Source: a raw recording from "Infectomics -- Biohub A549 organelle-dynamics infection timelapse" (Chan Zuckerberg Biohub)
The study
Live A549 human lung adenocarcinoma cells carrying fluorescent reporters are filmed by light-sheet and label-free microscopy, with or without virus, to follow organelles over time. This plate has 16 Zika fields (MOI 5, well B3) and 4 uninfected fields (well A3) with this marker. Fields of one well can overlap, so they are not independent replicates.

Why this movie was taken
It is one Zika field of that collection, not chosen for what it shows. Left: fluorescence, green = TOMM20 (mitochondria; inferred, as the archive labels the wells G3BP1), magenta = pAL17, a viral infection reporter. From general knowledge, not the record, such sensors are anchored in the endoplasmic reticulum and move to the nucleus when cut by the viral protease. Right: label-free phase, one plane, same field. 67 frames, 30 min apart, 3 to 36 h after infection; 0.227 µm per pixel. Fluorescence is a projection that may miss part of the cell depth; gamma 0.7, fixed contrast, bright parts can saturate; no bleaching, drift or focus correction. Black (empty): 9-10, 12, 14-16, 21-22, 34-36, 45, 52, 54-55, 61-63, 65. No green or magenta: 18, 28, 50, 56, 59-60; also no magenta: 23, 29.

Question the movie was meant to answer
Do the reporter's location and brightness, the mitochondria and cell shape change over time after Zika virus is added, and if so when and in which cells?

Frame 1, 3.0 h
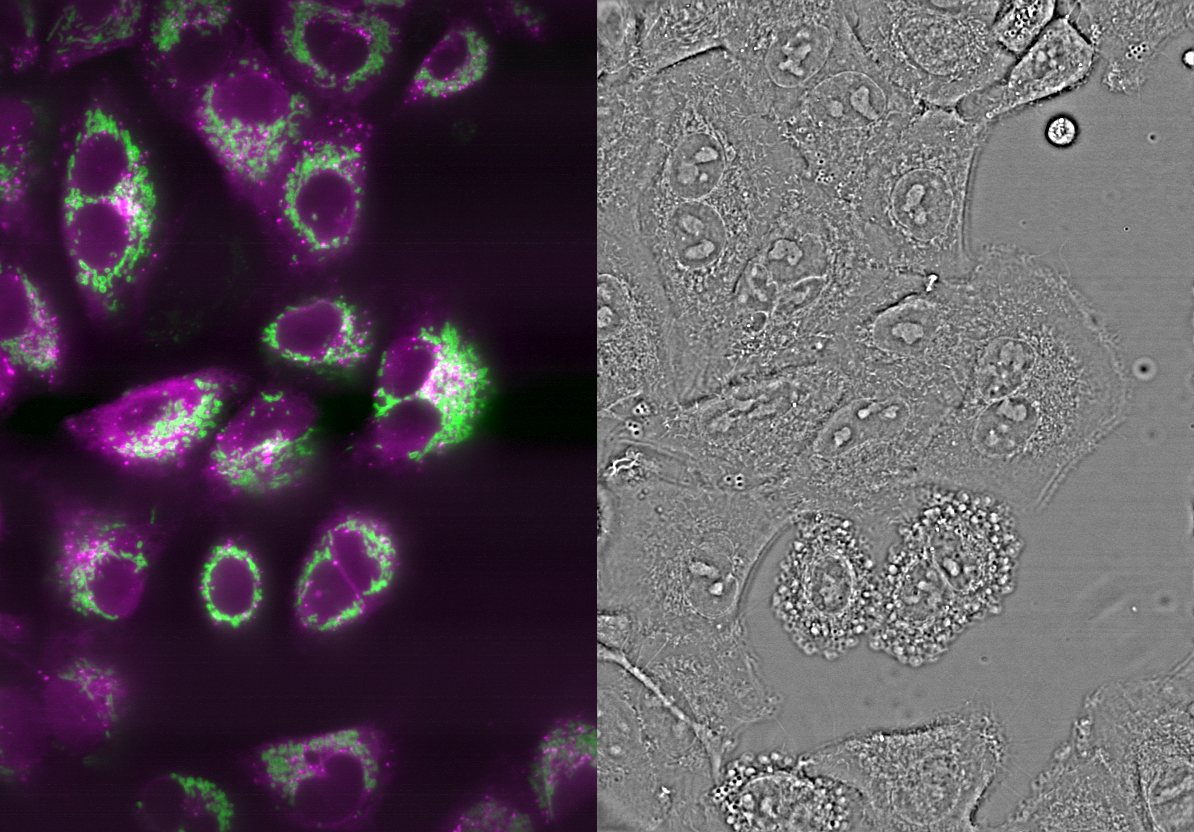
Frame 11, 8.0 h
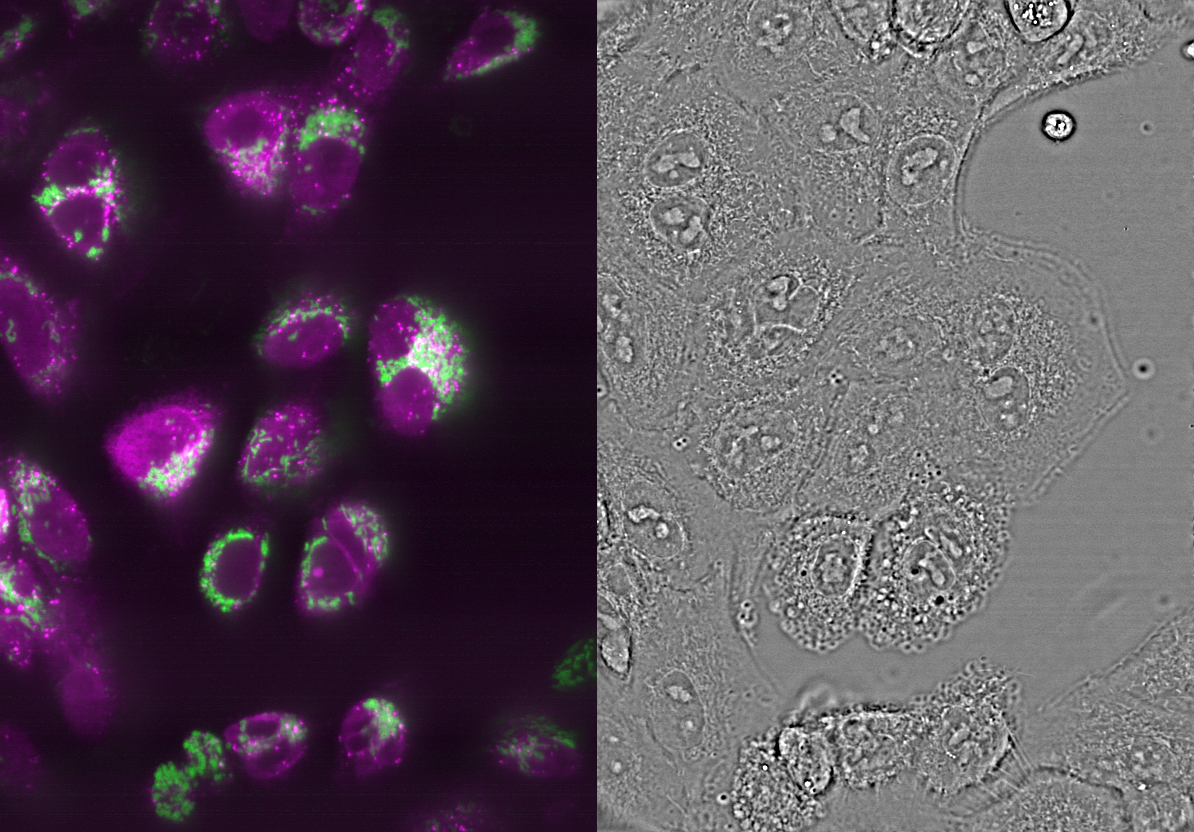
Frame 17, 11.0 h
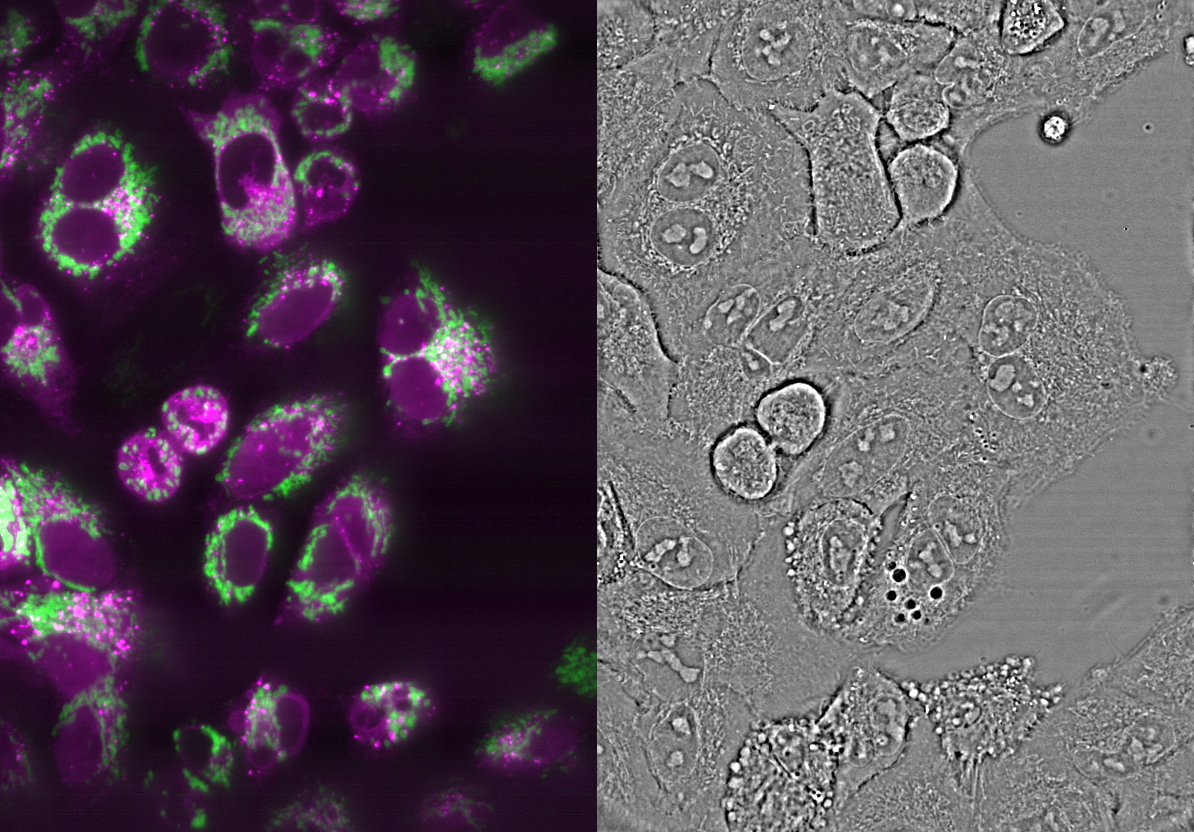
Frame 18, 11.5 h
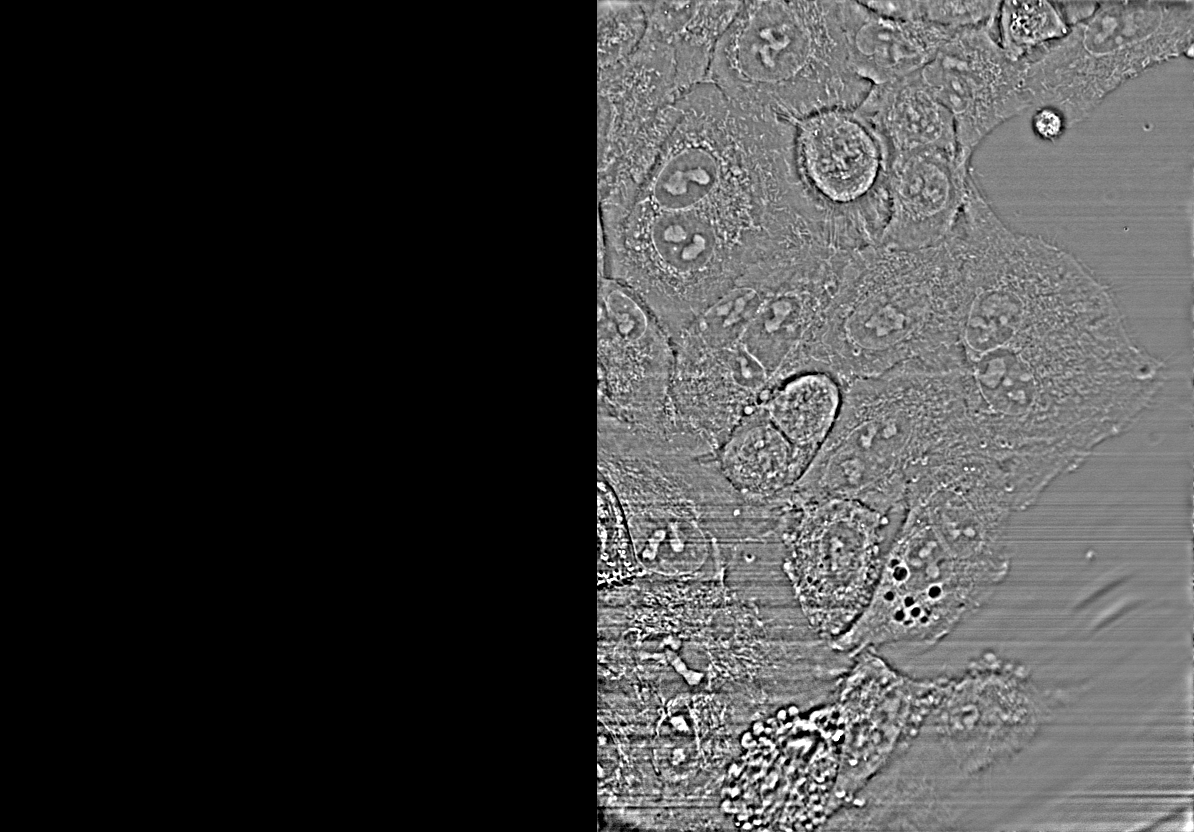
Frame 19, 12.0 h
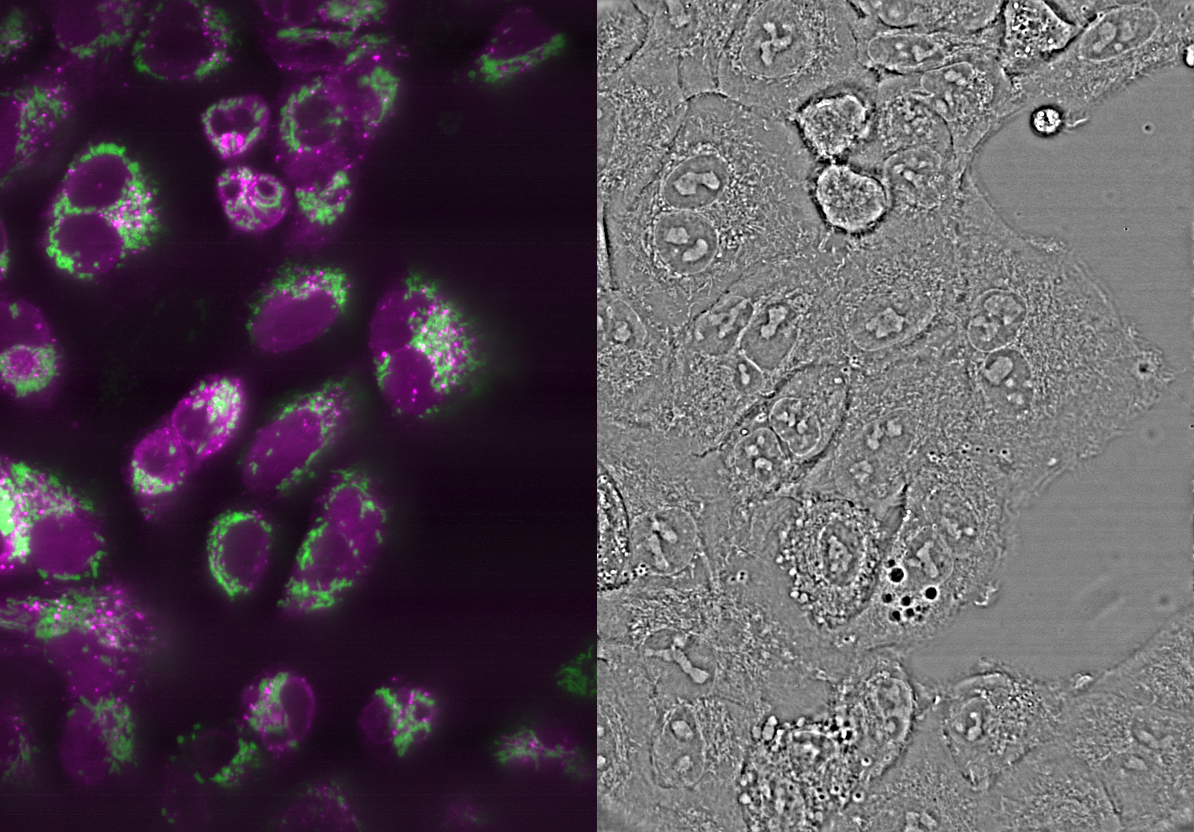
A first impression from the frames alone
Two nuclei pressed together in one blebbed body end up in separate cells with opposite reporter states. Frames: from 3 to 12 h two nuclei meet along a reporter-bearing line, both under the single outline of the right blebbed body. By about 16-21 h they lie in separate cells, and no rounding is evident between these views. The lower one fills with pAL17 and stays filled. The upper one stays dark to 28 h, rounds at 29 h and gives reporter-poor daughters. The notes treat these as unrelated neighbours. Inference: they may be late-separating sisters or a binucleate cell that divided its cytoplasm late. Either would give a pair with closely shared history and similar exposure but opposite viral protease output. Two overlapping cells is the plain alternative.

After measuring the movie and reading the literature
Pressed cell pair ends in opposite reporter states
In one Zika-infected culture, two nuclei that began pressed face to face ended in separate cells, one with the virus reporter switched on and the other at background until it divided; they may be sister cells, but their birth was not filmed.

What cannot be settled comes first. The pair was born, if it is a sister pair, before filming; no raw stack is available to find a membrane between the nuclei; and nothing measures virus directly.

What is seen is one event. Two nuclei pressed along a reporter-bearing line in a blebbed body at 3 h can be followed into separate-looking cells. The lower nucleus starts to gain reporter at about 18-21 h and reaches its cytoplasmic level near 22 h. The upper stays near half its cytoplasmic level at 21-26.5 h, rounds at 29 h and divides. In 6 of 6 measured frames from 22 to 26.5 h the lower nucleus is 1.9-2.8 times brighter. Uninfected sister nuclei can differ 1.8-fold and two nuclei of one cell 1.6-fold, so the earliest of these values are marginal and the later ones are clear.

The first reader's late division of a shared cytoplasm is neither shown nor excluded. The line, low mitochondrial signal at the contact and unequal cytoplasmic reporter all overlap with values from true binucleate cells, and two phase contours could be two nuclear envelopes. What favours recent, separate sisters is the overall geometry. One witnessed uninfected division produced the same flat nuclei, line and mirror mitochondrial caps for over 15 h, while two binucleate cells had wider-spaced nuclei, a one-sided shared mitochondrial cloud and joint filling. That control pair did not part by 36 h, so it speaks for kinship more than for finished cytokinesis.

Divergence between sisters is weaker still. Of three witnessed infected-field pairs followed to the end, all three finished positive in both members; one was split like this pair at 26.5 h and then caught up. A fourth pair was dark in both at 24.5 h. The upper cell may therefore be late rather than spared.

Projection and focus could have produced the early inequalities and could hide a membrane, but hardly the sustained split. Mixed reporter-positive and negative A549 cells under Zika are published (PMC5850402), as is wide flavivirus heterogeneity (PMC5826272); sister differences in antiviral response are cited as known (PMC10627821). This is one clean-looking example of a known kind, with kinship unproven.

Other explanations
1. Unrelated pressed or overlapping neighbours (about 25%). For: birth unseen; droplets in L; cytoplasmic pAL17 1.34-1.55x higher round U at 3-9 h. Against: flat matched faces and mirror caps like the witnessed sisters. That reporter difference is not decisive, as binucleates also reach 1.4x.

2. One binucleate cell, or sisters with unfinished cytokinesis, parting late without rounding (about 15%). For: one blebbed outline, no clear phase cleft until about 21-24 h, and no available test that shows a membrane earlier. Against: the 2 binucleates did not split while followed (one to 36 h; the other died at about 25.5 h), and the pair's mitochondrial caps are separate. The pAL17 line cannot decide: binucleates show 1.1-2.35x.

3. Focus or projection artefact. It can produce ratios up to about 1.8 here and could explain the early differences. It is unlikely for the 22-26.5 h split, which holds in 6 of 6 frames with both nuclei in view and agrees with N/C.

4. U is uninfected, or infected but late. Not separable. One witnessed sister pair was transiently split in the same way and then became positive in both, so simple delay is quite possible.

5. Mitosis dispersing nuclear reporter in U. Cannot explain 22-26.5 h, but makes the 28-29 h ratios (5.7-6.2) unusable and may reset the daughters.

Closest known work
Nearest: PMC5850402 (opened in passages), A549 cells with a Zika protease-cleaved nuclear GFP reporter filmed at MOI 10. Same: nuclear-positive and reporter-negative cells coexist in infected cultures. Differs: no sister or pressed pair in the passages read.

PMC10627821 (opened in passages): EMCV replication heterogeneity; its introduction says heterogeneity of the antiviral response has been reported in sister cells (its refs 28-29, not opened). Different virus and readout.

PMC5826272 (opened in passages): extreme single-cell DENV/ZIKV RNA heterogeneity, unsynchronised replication; no lineage.

PMC9640912 (opened in passages): ER-anchored flavivirus reporter, live nuclear translocation from about 8 h in DENV infection; no pairs.

Left as new: only one possible-sister example with this Zika reporter.

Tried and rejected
Tests the claim needs:
- Birth of the pair: cannot be run; it precedes frame 1.
- Membrane between nuclei in raw z-stacks: cannot be run; only a projection and one phase plane are available.
- Viral RNA or protein in U: cannot be run.
- Sister concordance: run on few pairs, and it does not support lasting divergence.

Witnessed infected-field sister pairs (hand-placed points):
- main, born about 11 h: B/A 0.94 at 24.5 h, 1.85 at 26.5 h (A dark, B filled), 0.50 and 0.53 later; both positive at the end.
- main, about 12 h: 1.07, 1.50; both bright.
- B_3_001002, about 4.5 h: 0.56, 0.47; both nuclei filled, one dimmer.
- main, right pair at about 11 h: 92 v 112 at 24.5 h, both dark; not followed to the end.
- U's daughters: 0.56, 1.27, 1.12; both low.

Other failures: watershed areas leaked, so cells were not aged by nuclear size. Rim profiles across the contact stepped on one rim (1.13-2.35) and not consistently on the other (0.88-1.40), so they do not prove a membrane. The pAL17 line and contact TOMM20 fail as membrane tests because binucleates overlap with the pair.

